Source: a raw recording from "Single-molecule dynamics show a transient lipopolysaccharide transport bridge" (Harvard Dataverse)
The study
The authors film single dye-labelled subunits (LptA, B, C, D or E) of the machine that carries LPS from the inner to the outer membrane. Some recordings are fast, for tracking; others are slower, for spot lifetimes. Other sets involve induced LptC variants or LpxC inhibition, with controls.

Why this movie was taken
It is one of several lifetime recordings of labelled LptB, the cytoplasmic ATPase of the inner-membrane complex, in untreated bacteria (inferred to be live Escherichia coli). Grey is labelled LptB; tag and exact dye are unknown. TIRF lights only the side of each cell next to the coverslip; cell outlines are not shown. No stimulus is recorded. The 150 frames are 0.50 s apart (0 to 74.8 s; exposure unknown), the start of a 400-frame, 200 s recording. The view is a spot-rich 30.7 µm square cropped from an 82 µm field, 0.080 µm per pixel, lightly smoothed, background-subtracted, at fixed contrast; the brightest objects saturate. Bleaching and drift are uncorrected. Spots can also vanish by bleaching, blinking or leaving the lit zone; some may be dye stuck to the glass. Brightness and spot counts are not comparable between movies.

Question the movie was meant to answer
How do individual LptB spots behave over time in untreated cells, and how long does each remain detectable?

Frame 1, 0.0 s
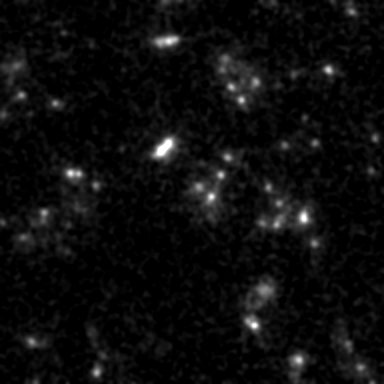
LptB is the motor of the LPS export machine. In work on E. coli, two LptB subunits sit on the cytoplasmic face of the inner membrane beneath LptF and LptG, with LptC attached. Their ATP binding and hydrolysis drive LPS out of the inner membrane onto LptC, then along a periplasmic bridge of LptA to LptD/LptE, which inserts it into the outer surface. An LptB complex tied into a bridge should be held nearly still, whereas an unbridged complex could diffuse in the inner membrane, and LptB free in the cytoplasm would move too fast to form a sharp spot. Following individual spots therefore probes how long LptB stays confined, with dye bleaching setting an upper limit on what can be seen.

At the start, labelled LptB lies in discrete, near-diffraction-limited spots, several gathered in groups a few micrometres across that probably mark single cells or neighbours. Fainter haze within some groups may be mobile or out-of-focus LptB. Spots differ in brightness, so some probably hold more than one dye, possibly both subunits of a dimer or nearby complexes; the saturated elongated objects are unlikely to be single molecules. Isolated spots could be dye on glass. One frame cannot show which LptB is stationary.

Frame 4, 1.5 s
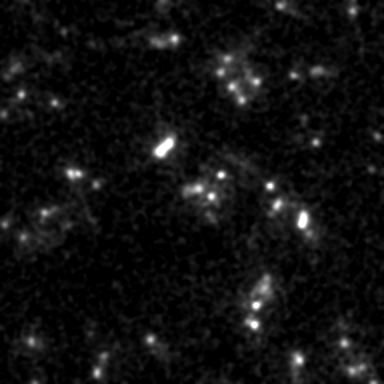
LptB is already separating into two behaviours: some molecules are held in place while others move within the membrane. In the upper cell group, three spots keep their positions to within about a spot width for 1.5 s, as do two in the central group and several isolated ones. A membrane complex diffusing at even 0.05 µm²/s would typically stray about half a micrometre in that time, so these are probably tethered, as expected for LptB in a bridged complex, although dye stuck to the glass would also stay put.

Other LptB is not held. At the edge of the central group, one spot fades within 0.5 s and leaves a faint, elongated haze, which fits release into diffusion better than simple bleaching. Elsewhere, a bright isolated spot blurs and shifts by nearly a micrometre. Conversely, near the bottom of the field, haze at 1.0 s gives way to a sharp spot at 1.5 s, possibly a mobile LptB being captured, though a brief pause or dye recovery could look the same.

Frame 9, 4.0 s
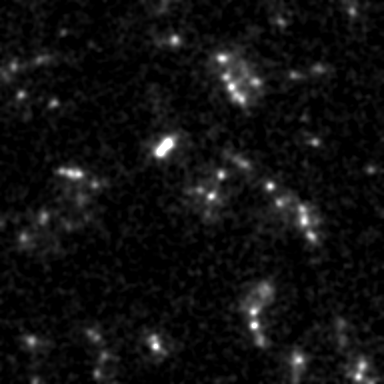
LptB's two populations persist to 4.0 s, and they lie side by side within the lower cluster of cells. One LptB spot there stays fixed within about a spot width throughout, while the haze beside it keeps changing shape. The spot lies almost a micrometre beyond that haze, probably in an adjoining cell, so this pair does not show held and mobile LptB sharing one membrane. The spot between them weakens and blurs, then is sharp again about half a micrometre nearer the fixed one. That could be slow movement, or one molecule lost and another captured. A further spot appears beyond the fixed one at 2.5 s and remains, though dimmer, perhaps a new capture.

Two central-group spots and three in the upper group also hold, strengthening the case for confinement over several seconds, though glass-bound dye remains possible.

Between 3.0 and 4.0 s, a saturated object in the right-hand chain dims and resolves into two adjacent spots, which suggests that several labelled molecules overlapped there. Bleaching or departure of some LptB would explain this equally well.

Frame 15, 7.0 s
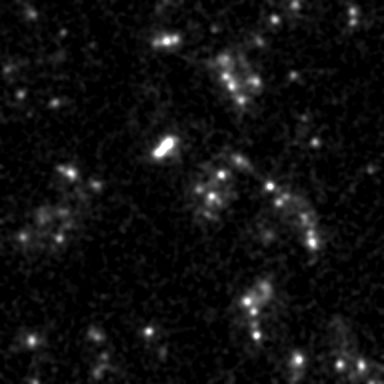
Confined LptB is turning over: in the lower group, the pool of stationary molecules loses one and gains another within half a second. The LptB spot that had stayed fixed since the start keeps its position to 6.5 s, then drops to a faint remnant at 7.0 s. A sudden loss in place fits one dye bleaching from a spot holding more than one, or release of a complex. At the same moment a sharp spot appears about 2 µm away, at the edge of the mobile haze. That is far for a membrane complex to travel in 0.5 s, so this is probably a different LptB captured from the haze, though dye recovery is possible.

Other LptB stays held: two neighbours in this group and several upper-group spots remain in place for at least 2.5 s. At the top, a lone spot is joined by others in a row by 7.0 s, probably along one cell. By contrast, a spot below the right-hand chain is distinct only at 6.5 s, probably a passing molecule or brief, failed capture.

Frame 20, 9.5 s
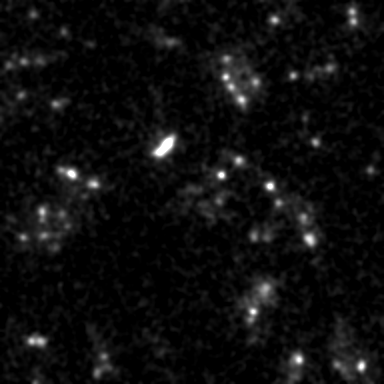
Several confined LptB molecules are lost in quick succession, and the manner of loss differs between them. In the lower group, two spots fade within about a second, one between 7.5 and 8.5 s and the other after 8.0 s, while the LptB between them stays fixed. The persisting haze shows that mobile LptB remains among these cells. A central-group spot also vanishes after 8.0 s, while its neighbour holds. These losses could be bleaching or release.

A bright isolated LptB spot gives better evidence for release: after 8.0 s it dims, stretches and by 9.0 s lies about 0.7 µm away before disappearing. Bleaching in place would not move it, and this also argues against dye fixed to the glass.

Below the right-hand chain, blurred LptB sharpens at 7.5 s, shifts by over half a micrometre, holds from 8.0 to 8.5 s, then dissolves into faint patches. This is probably brief confinement of mobile LptB. Meanwhile, three upper-group spots remain in place, so the longer-lived bound state persists.

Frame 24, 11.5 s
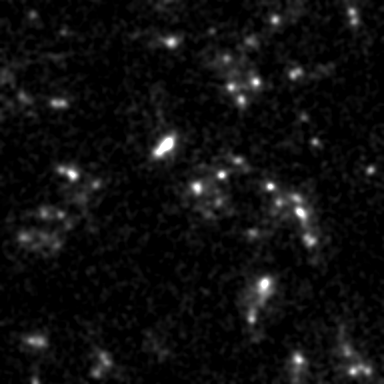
Mobile LptB is being captured into held positions while older confined molecules are lost, so the stationary pool keeps exchanging. The clearest capture is in the central group. Haze beside its two upper spots gives way at 11.0 s to a sharp LptB spot that is in the same place, and brighter, at 11.5 s. That fits a diffusing complex becoming tethered, possibly by joining an LptA bridge, though one second cannot separate engagement from a pause, and the brightening may mean a second labelled LptB.

In the upper group, one LptB spot fades between 9.5 and 10.0 s while three close neighbours hold, so this is local bleaching or release. The fixed LptB of the lower group fades by 10.5 s, leaving haze. The spot there at 11.5 s lies about half a micrometre away, where a weaker spot sat at 9.5 s, so it is probably not the original complex.

In the right-hand chain two LptB spots stay fixed, while others nearby shift, brighten or dim, again mixing held and mobile complexes.

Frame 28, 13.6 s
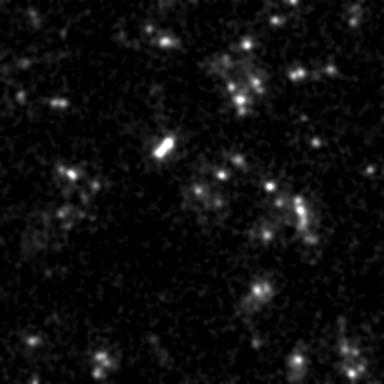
LptB in the lower group spends most of this interval mobile, with held spots absent for over a second. Its sharp spots at 11.5 s give way by 12.0 s to haze that keeps changing shape, and at 13.6 s two adjacent sharp spots appear within it. Release followed by fresh slowing would look like this, but the haze was already present before the spots were lost, so bleaching of the earlier ones and arrival of different LptB fits equally well. One frame also cannot show that these are true captures.

The central-group capture noted earlier now looks less secure, since that spot fades at 12.0 s, returns at 12.6 s and then weakens. Brief encounters, or dye blinking, fit better than stable bridge joining. At the lower end of the right-hand chain, LptB sharpens for about half a second, then blurs at 13.1 s, again suggesting short confinement.

Longer holding persists alongside this: three upper-group spots and two in the right-hand chain stay put, the former since the start. A new upper-group spot, present at 13.1 and 13.6 s, is a possible capture.

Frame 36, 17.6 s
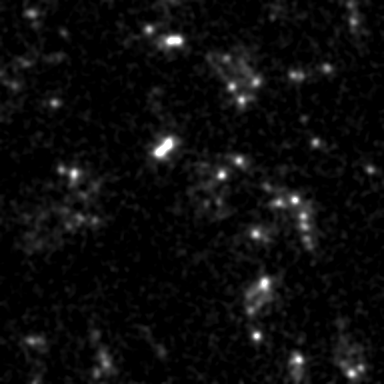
LptB keeps exchanging between mobile and held states, and its mobile pool outlines more than one cell. In the lower group, the two sharp spots dissolve by 15.1 s into haze that at 17.6 s forms two parallel strands about 0.8 µm apart. Isolated rods in this field each give a single strip 0.7 to 0.8 µm wide, as expected if only the membrane touching the glass is lit, so the strands are probably two cells lying side by side. The upper group's strands, nearly 2 µm apart, are too far apart to be the sides of one cell. Such haze fits LptB diffusing in the inner membrane but does not exclude LptB in the cytoplasm.

In the lower group, LptB sharpens at one end by 14.6 s, peaks at 15.6 s and fades by 16.6 s, a hold of about 1.5 s. Another spot is bright at the opposite end at 17.1 and 17.6 s. Just below, a faint spot gives way to a sharp one that holds from 16.1 to 17.6 s, a better capture candidate.

In the right-hand chain, a spot held since the start is present at 16.1 s but nearly gone by 17.6 s, through bleaching or release. Three upper-group and two central-group spots still hold, consistent with bridged LptB.

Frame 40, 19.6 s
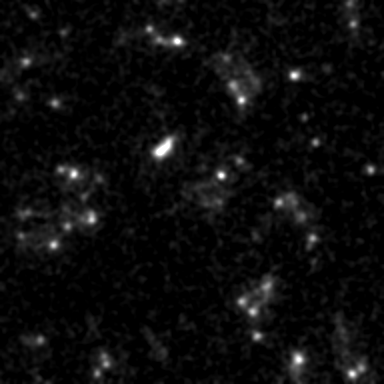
Several long-held LptB molecules are lost or weaken in this interval, while mobile LptB supplies new candidate captures. In the right-hand chain, the brightest LptB spot holds through 18.1 s, drops sharply by 18.6 s and is replaced by irregular haze at 19.1 to 19.6 s, while its neighbour stays put. Local release is plausible, though bleaching over passing mobile LptB would look similar. Two upper-group spots that had held since the start end their long stay together: one dissolves into haze after 18.6 s and the other blurs, leaving one sharp. A central-group spot dims by about half in place, but it has varied as much before (near 16 s), so flicker or axial movement fits better than loss of dyes.

In the lower group, LptB at one end weakens while a spot at the opposite side appears at 18.6 s and holds to 19.6 s, possibly a new capture. The candidate just below has now lasted about 3.5 s, strengthening that reading.

The saturated object near the top separates into two spots, one shifting about 0.4 µm before dimming, so it contains at least two labelled LptB.

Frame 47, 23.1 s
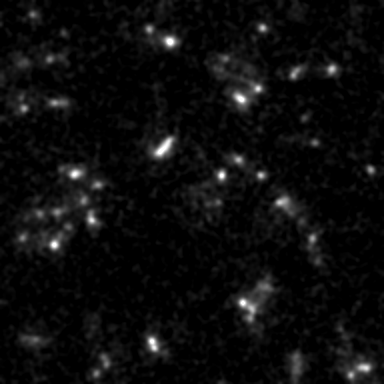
LptB continues to trade places between the held and mobile pools, and this interval gives a clear candidate release. Near the bottom of the field, a bright spot that had held since the start stays through 22.1 s, then by 22.6 s gives way to an elongated haze that persists at 23.1 s. Bleaching alone would not leave such a strand, although some haze lay beneath the spot beforehand. By contrast, the candidate capture below the lower group vanishes by 20.1 s without clear residue, so its roughly 3.5 s hold could have ended by bleaching or release.

Mobile LptB also supplies new held spots. In the upper group, a faint spot beside the haze comes and goes near 20.1 s, then LptB is sharp from 22.1 to 23.1 s about half a micrometre from the spot lost after 18.6 s, probably a new capture rather than a return. A close pair of spots sharpens by 22.1 s where haze lay at 19.6 s, left of the lower group, and stays. In the lower group the edge spot holds throughout, and a companion beside it holds from 19.6 to 22.6 s before blurring. One central-group spot also holds, consistent with tethering.

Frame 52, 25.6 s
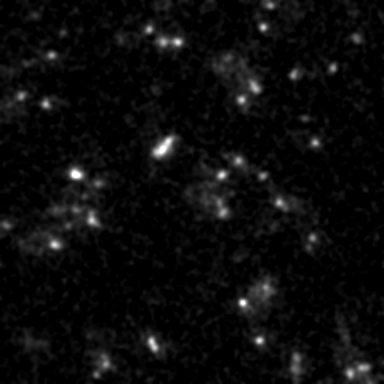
Held LptB can be lost and regained at the same position, so a vanished spot does not always mean permanent release. In the crowded left-hand group, a sharp LptB spot weakens and smears at 24.1 s, then returns in nearly the same place by 24.6 s and stays to 25.6 s. A neighbour nearly disappears at 24.1 s, recovers by 25.1 s and dims again. Dye blinking, brief untethering or axial movement could do this, and would shorten apparent lifetimes. Other LptB in this group is sharp at 23.1 s but dissolves into shifting haze by 24.1 s, while two brighter spots hold.

Just below the lower group, a faint spot at 23.6 s sharpens at 24.1 s and holds for 1.5 s, probably a capture. The lower-group edge spot and two upper-group spots persist, consistent with tethered complexes beside membrane-diffusing LptB. Near the top, LptB blurs and then resolves into two spots over a micrometre apart, showing continued mobility.

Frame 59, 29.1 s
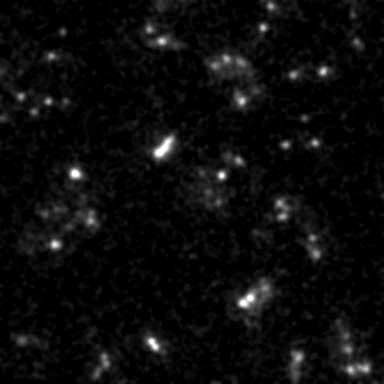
Mobile LptB spreads through the upper group as held molecules give way, but the group is a cluster of cells rather than one. One held spot weakens at 26.1 s and merges into haze by 26.6 s. The haze then looks ring-like around a darker middle at 26.6 to 27.1 s, with sides nearly 2 µm apart, too wide for a single rod whose lit strip is under 1 µm. Neighbouring cells with a gap between them explain it better than one cell's envelope. By 29.1 s LptB is concentrated in several spots in an arc at the far end. The other held spot stays put throughout, so a tethered complex persists while LptB in or beside its cell remains mobile.

To the right, LptB spreads into a row of blurred spots at 27.1 s, then is sharp at one end at 29.1 s. Below it, a spot is faint at 27.1 s, sharp at 27.6 s and again from 28.6 s, a possible capture.

The candidate capture below the lower group is gone by 26.1 s, so it was short-lived. The lower-group edge spot and one central-group spot persist; at 29.1 s a second bright LptB spot appears beside the former, perhaps only passing.

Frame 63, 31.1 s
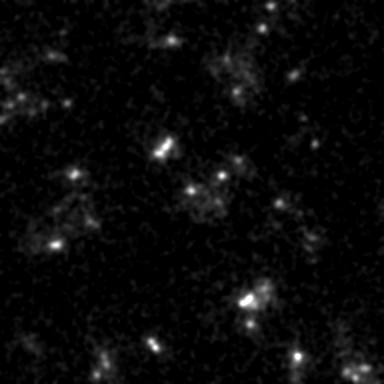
LptB in the upper group is confined only briefly at several points across this cluster of cells. Its long-held spot, in place since the start, blurs at 29.6 s and has left its position by 30.1 s. A weaker spot then holds about 0.8 µm away until 31.1 s, either the released complex slowed again or a different LptB. Meanwhile spots edge the group at 30.1 to 30.6 s, two of them fixed nearly 4 µm apart and so probably in separate cells, yet both dissolve into haze by 31.1 s. These are probably encounters too short for stable bridging.

The second lower-group spot stays beside the edge spot to at least 30.6 s before the two blur together, so it was probably held. New sharp LptB emerges at 31.1 s from haze in the central group, just below the lower group and near the bottom; these are only candidate captures.

Two right-hand spots disappear by 29.6 and 30.1 s while a close neighbour of each remains, through bleaching or release. One central-group LptB still holds, consistent with a tethered complex.

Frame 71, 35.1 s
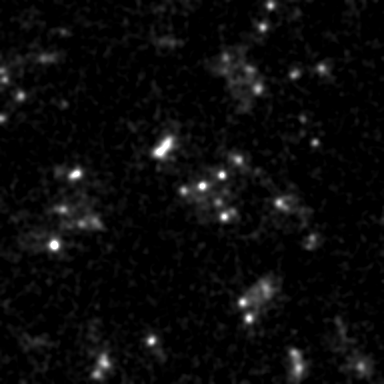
The candidate captures noted at 31.1 s now diverge, and none simply matures into long holding at its first position. Near the bottom, that spot dims by 31.6 s and becomes a strand by 32.6 s. In the central group, the first LptB is still in place at 32.1 s when a brighter spot appears about 1 µm away. The two lie side by side, so the brighter one is a different LptB; it holds to 35.1 s, while the first weakens and strays. LptB just below the lower group stays sharp, but shifts by almost half a micrometre at 33.6 s, so it is either slowly mobile or was replaced.

Better captures follow in the central group: LptB sharpens where a weak spot lay, at 33.1 s, and holds for 2 s, as expected if it has become tethered. In the lower group, the edge spot stays fixed while its companion moves around it and is no longer distinct by 33.1 s.

Near the top, a spot steady to 33.1 s blurs, shifts and fades into elongated haze, favouring release. Near the bottom, one of two adjacent spots vanishes by 32.6 s while the other holds, through bleaching or release.

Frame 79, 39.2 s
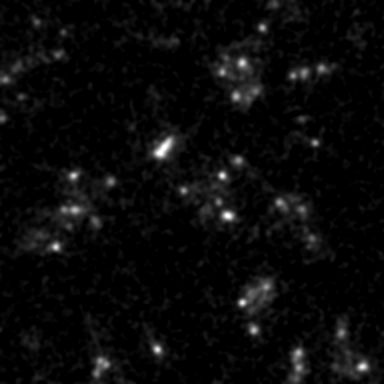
LptB is seen here leaving a held position and settling again nearby, which suggests that one complex can cycle between states. Near the bottom, an isolated LptB spot holds to 36.1 s, blurs at 36.6 s, then sharpens about 0.7 µm away by 37.7 s and stays to 39.2 s. With few neighbours this is plausibly the same complex, although it settles within about 0.3 µm of where a companion had been lost near 32 s, so return of that dye or recapture at the same place also fits.

In the central group, one of two bright neighbours holds to 36.6 s, blurs, shifts about 0.7 µm by 37.7 s and is gone by 38.7 s, favouring release over bleaching; the other stays fixed, as expected if tethered. Below the lower group's steady edge spot, LptB vanishes by 36.6 s. Another is there from 37.7 s, first about 0.7 µm from the lost position and about 1 µm by 39.2 s, so it is slowed rather than firmly held.

By contrast, the brightest left-hand spot drops to roughly half its brightness in place by 37.7 s and persists, better matching bleaching within a spot holding more than one dye.

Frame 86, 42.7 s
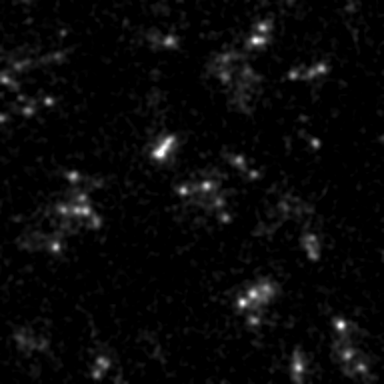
LptB in the upper group shifts almost wholly into its mobile state, so tethering there is temporary. Its uppermost bright spot is gone by 41.2 s. Another settles about 0.8 µm from a previous spot at 39.7 s, holds to 41.2 s and fades by 42.7 s. The remaining haze fits release better than bleaching alone, although bleaching over mobile LptB is possible.

The longest hold so far ends in the central group: the LptB fixed there since the start weakens at 41.2 s and is gone by 41.7 s, after at least 41 s without a gap. It fades in place, so bleaching is at least as likely as release, and its position at the edge of the group's haze leaves glass-bound dye possible. LptB then strengthens about 1.5 µm away, probably a different complex. Another bright spot in this group dims abruptly in place by 39.7 s, suggesting loss of one or more dyes.

Elsewhere, new positions fill. Above the upper group, LptB becomes bright at 41.2 s beside a steady spot and stays for at least 1.5 s. Another appears within the lower group's haze at 41.2 s, next to the persistent edge spot. Both are candidate captures. The resettled isolated spot near the bottom disappears by 42.2 s after roughly four seconds, through bleaching or release.

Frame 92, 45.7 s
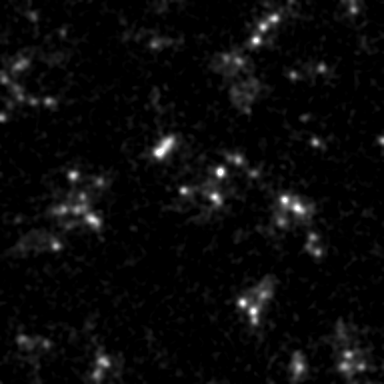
LptB goes from mostly mobile to mostly confined at the top of the cell cluster just above and to the right of the lower group, the reverse of the upper-group shift at 42.7 s. Faint haze there becomes two spots by 43.7 s; one brightens and stays fixed to 45.7 s, a good capture candidate. A neighbour strays from it and dims, while a third shifts about 0.7 µm closer between 44.7 and 45.7 s, so the others are not yet held.

In the lower group, the 41.2 s candidate is gone by 43.2 s, but LptB settles below the persistent edge spot at 43.7 s and holds for 2 s. Above the upper group, a third spot joins the two steady ones and holds from 44.2 s.

Central-group LptB vanishes at 43.2 s and reappears at the same site only at 44.7 s, and the site of the spot lost at 41.7 s is bright again at 45.2 and 45.7 s; both fit blinking or a revisit. Near the bottom right, a bright spot holds to 44.2 s, weakens and is lost by 45.2 s; a faint strand at 45.7 s allows for release, but bleaching over mobile LptB fits too.

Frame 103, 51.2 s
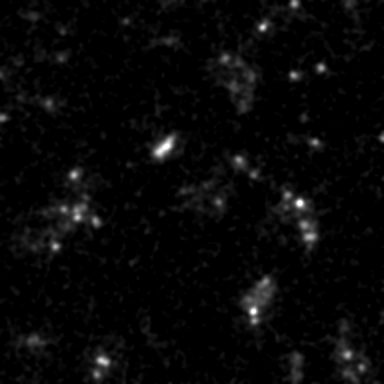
Held LptB thins modestly across the field while the mobile pool persists, so most losses cannot yet be assigned to bleaching or to release. The clearest loss is the lower group's long-held edge spot, which stays bright to 48.2 s and is gone by 49.2 s after about 30 s. Haze covers its site afterwards, but that haze was already alongside. LptB that settled just below it has now held about 7.5 s, a stronger tethering candidate.

The capture just above and to the right of this group was temporary: that spot holds to 47.7 s, weakens beside ring-like haze at 48.2 s and is gone by 49.2 s. The spot that had drawn close by 45.7 s lies beside it throughout, is missing only at 48.2 s and then holds from 48.7 to 51.2 s about 1.2 µm from the lost one. It is therefore probably this neighbour that became held, rather than the lost complex resettling.

In the central group, three spots are lost at different times over the remaining haze, one after holding about 16 s, while two outer ones hold. Near the top, LptB at one site sharpens at 46.7 s, blurs, returns at 48.2 to 49.2 s and dissolves, fitting repeated brief confinement. In the upper group, LptB holds weakly at one position through 50.2 s; after its loss the group is almost entirely mobile.

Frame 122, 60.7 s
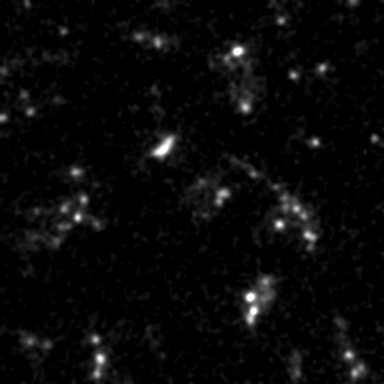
Confined LptB appears again at several sites, so new capture offsets part of the loss to bleaching or release. In the lower group, haze sharpens into a spot from 54.8 s that stays within a spot width to 60.7 s, a good capture candidate, with little change in brightness after 56.2 s. A further spot settles at the group's lower edge from about 58.3 s. The nearby settled LptB has now held for about 17 s, strengthening the tethering case.

In the upper group, which was almost entirely mobile, LptB sharpens at the top at 54.8 s and holds for 6 s, brightening towards the end, perhaps with a second labelled LptB.

Some sites are refilled. Just above and to the right of the lower group, two spots in neighbouring rods hold at 56.2 s, are gone by 57.7 s, and LptB is back near both positions by 60.7 s, while a spot at the cluster's lower end stays throughout. Near the bottom, a spot at one site is bright at 52.7 s, lost by 56.2 s and back at 57.7 s. Mobile LptB may revisit favoured sites, possibly persisting bridges, but the dye may blink, and in such narrow cells chance returns are also likely.

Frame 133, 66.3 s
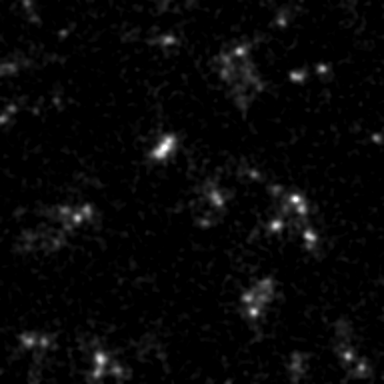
LptB keeps alternating between mobile and held states, and the refilled sites come back once more. In the cell cluster just above and to the right of the lower group, an inner spot is lost by 61.7 s and LptB is sharp close to that site from 64.8 to 66.3 s, drifting slightly. Along the cluster's right-hand rod, two spots are sharp at 63.3 s, dissolve into haze at 64.3 s and sharpen again, while LptB at its lower end never moves. Blinking would not spread a spot into haze, so mobile LptB probably visits these places repeatedly, by preference or by chance in a narrow cell.

In the central group, LptB holds from 61.7 to 64.3 s, weakens and is gone by 65.3 s. Blurred LptB appears about 0.9 µm away only at 66.3 s, so it may be a different molecule, and bleaching or release could explain the loss.

In the lower group, the captured bright spot drops sharply in place after 65.8 s, consistent with bleaching or partial loss. Its neighbour still holds, now about 22 s, supporting tethering. The upper group's lower spot disappears by 62.8 s, but its top spot persists, dimmer.

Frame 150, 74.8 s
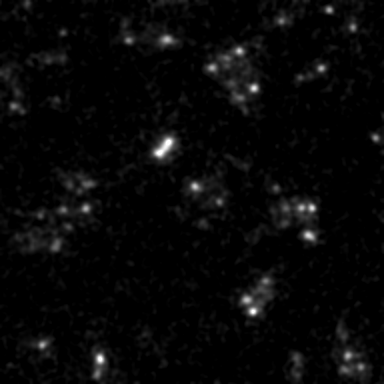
LptB now shows its clearest long confinement alongside continued brief holding. The lower group's settled LptB stays within a spot width to 74.8 s, about 31 s in all. It appeared from haze, keeps a steady brightness and is never missing, strongly supporting tethering, though rapid hidden replacement at that site remains possible. Just beyond it, another LptB is sharp at 67.8 and 69.3 s but gone by 70.3 s. The nearby spot that dimmed earlier blurs into haze, then brightens close to its old site at 74.8 s, so renewed capture or dye recovery now competes with permanent bleaching.

In the cell cluster above and to the right, the inner site empties by 67.8 s, refills at 68.8 to 69.8 s and empties again by 70.3 s, suggesting another revisit. LptB on the cluster's outer edge holds from 70.3 s, a good capture candidate, while the lower-end spot stays fixed.

The upper group's top spot persists, about 20 s after its capture. Two sharp spots emerging from haze beside it at 74.8 s are only candidate captures. In the central group one LptB holds dimly throughout, while brighter neighbours come and go.

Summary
LptB powers LPS export from beneath LptF/LptG. In other work, LptC and LptA link this complex to LptD/LptE, so LptB in a bridge should be nearly still. Here LptB split by 1.5 s into held spots and mobile haze, and both lasted to 74.8 s, side by side within clusters of rod-shaped cells. The paired strands at 17.6 s and the ring at 26.6 to 27.1 s are probably neighbouring cells, since isolated rods give a single strip, so the haze fits membrane-bound LptB without proving it. Most held spots lasted 4 s or less, but some outlasted 20 s. A central-group spot held from the start to 41.2 s, the lower group's edge spot from 18.6 to 48.7 s, and LptB that settled below it at 43.7 s still held at 74.8 s. Some losses left shifting haze, suggesting release; others dimmed in place, as in bleaching. Sharp spots fell by about 30% over the movie, with new ones still arriving after 51.2 s. Tethering in bridges is the likeliest cause of long holding, but the bridges were not seen.

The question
The movie answers this partly. It clearly shows that LptB exists in held and mobile forms (1.5 s onward) and that detectable holding varies widely: under 1 s for some spots (6.5, 13.6 s), about 4 s for the resettled isolated spot (37.7 to 41.7 s), at least 31 s for the lower group's settled spot, which outlasts the movie, and at least 41 s for the central-group spot, whose start was not seen. It does not give true binding lifetimes. Spots present at the start or end are cut off, bleaching is uncorrected, and blinking or revisits (24.1, 45.2 s) can split or join events. Still spots in isolation or at the edge of a group's haze, including the central one, may be dye on glass.

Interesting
LptB returned to nearly the same sites after gaps. The lower group's settled site was also occupied at about 4 to 10 s, 15 to 16 s and 20 to 23 s, and sites above and to the right were refilled between 56.2 and 69.8 s. Partial bridges might persist and recapture LptB. Confidence is low, because the lit strip of each cell is so narrow that chance gives almost as many returns. Two-colour imaging with LptD, fixed-cell blinking controls and simulated random revisits would test this.

Brief encounters greatly outnumbered long holds (31.1 to 35.1 s), which might mean bridging takes several steps and often fails. Confidence is low to moderate, because momentary peaks in the haze add to the brief class. Survival curves at several laser powers, and with LptA depleted, could show whether only the long class needs a bridge.

The upper group lost its bright held spots by 42.7 s, kept one weak one until 50.2 s, and regained a sharp spot at 54.8 s. LPS supply could fluctuate within a cell, but few molecules spread over several cells, or a focus change, could look alike. Confidence is low. Many outlined cells, focus markers and LpxC inhibition would test it.

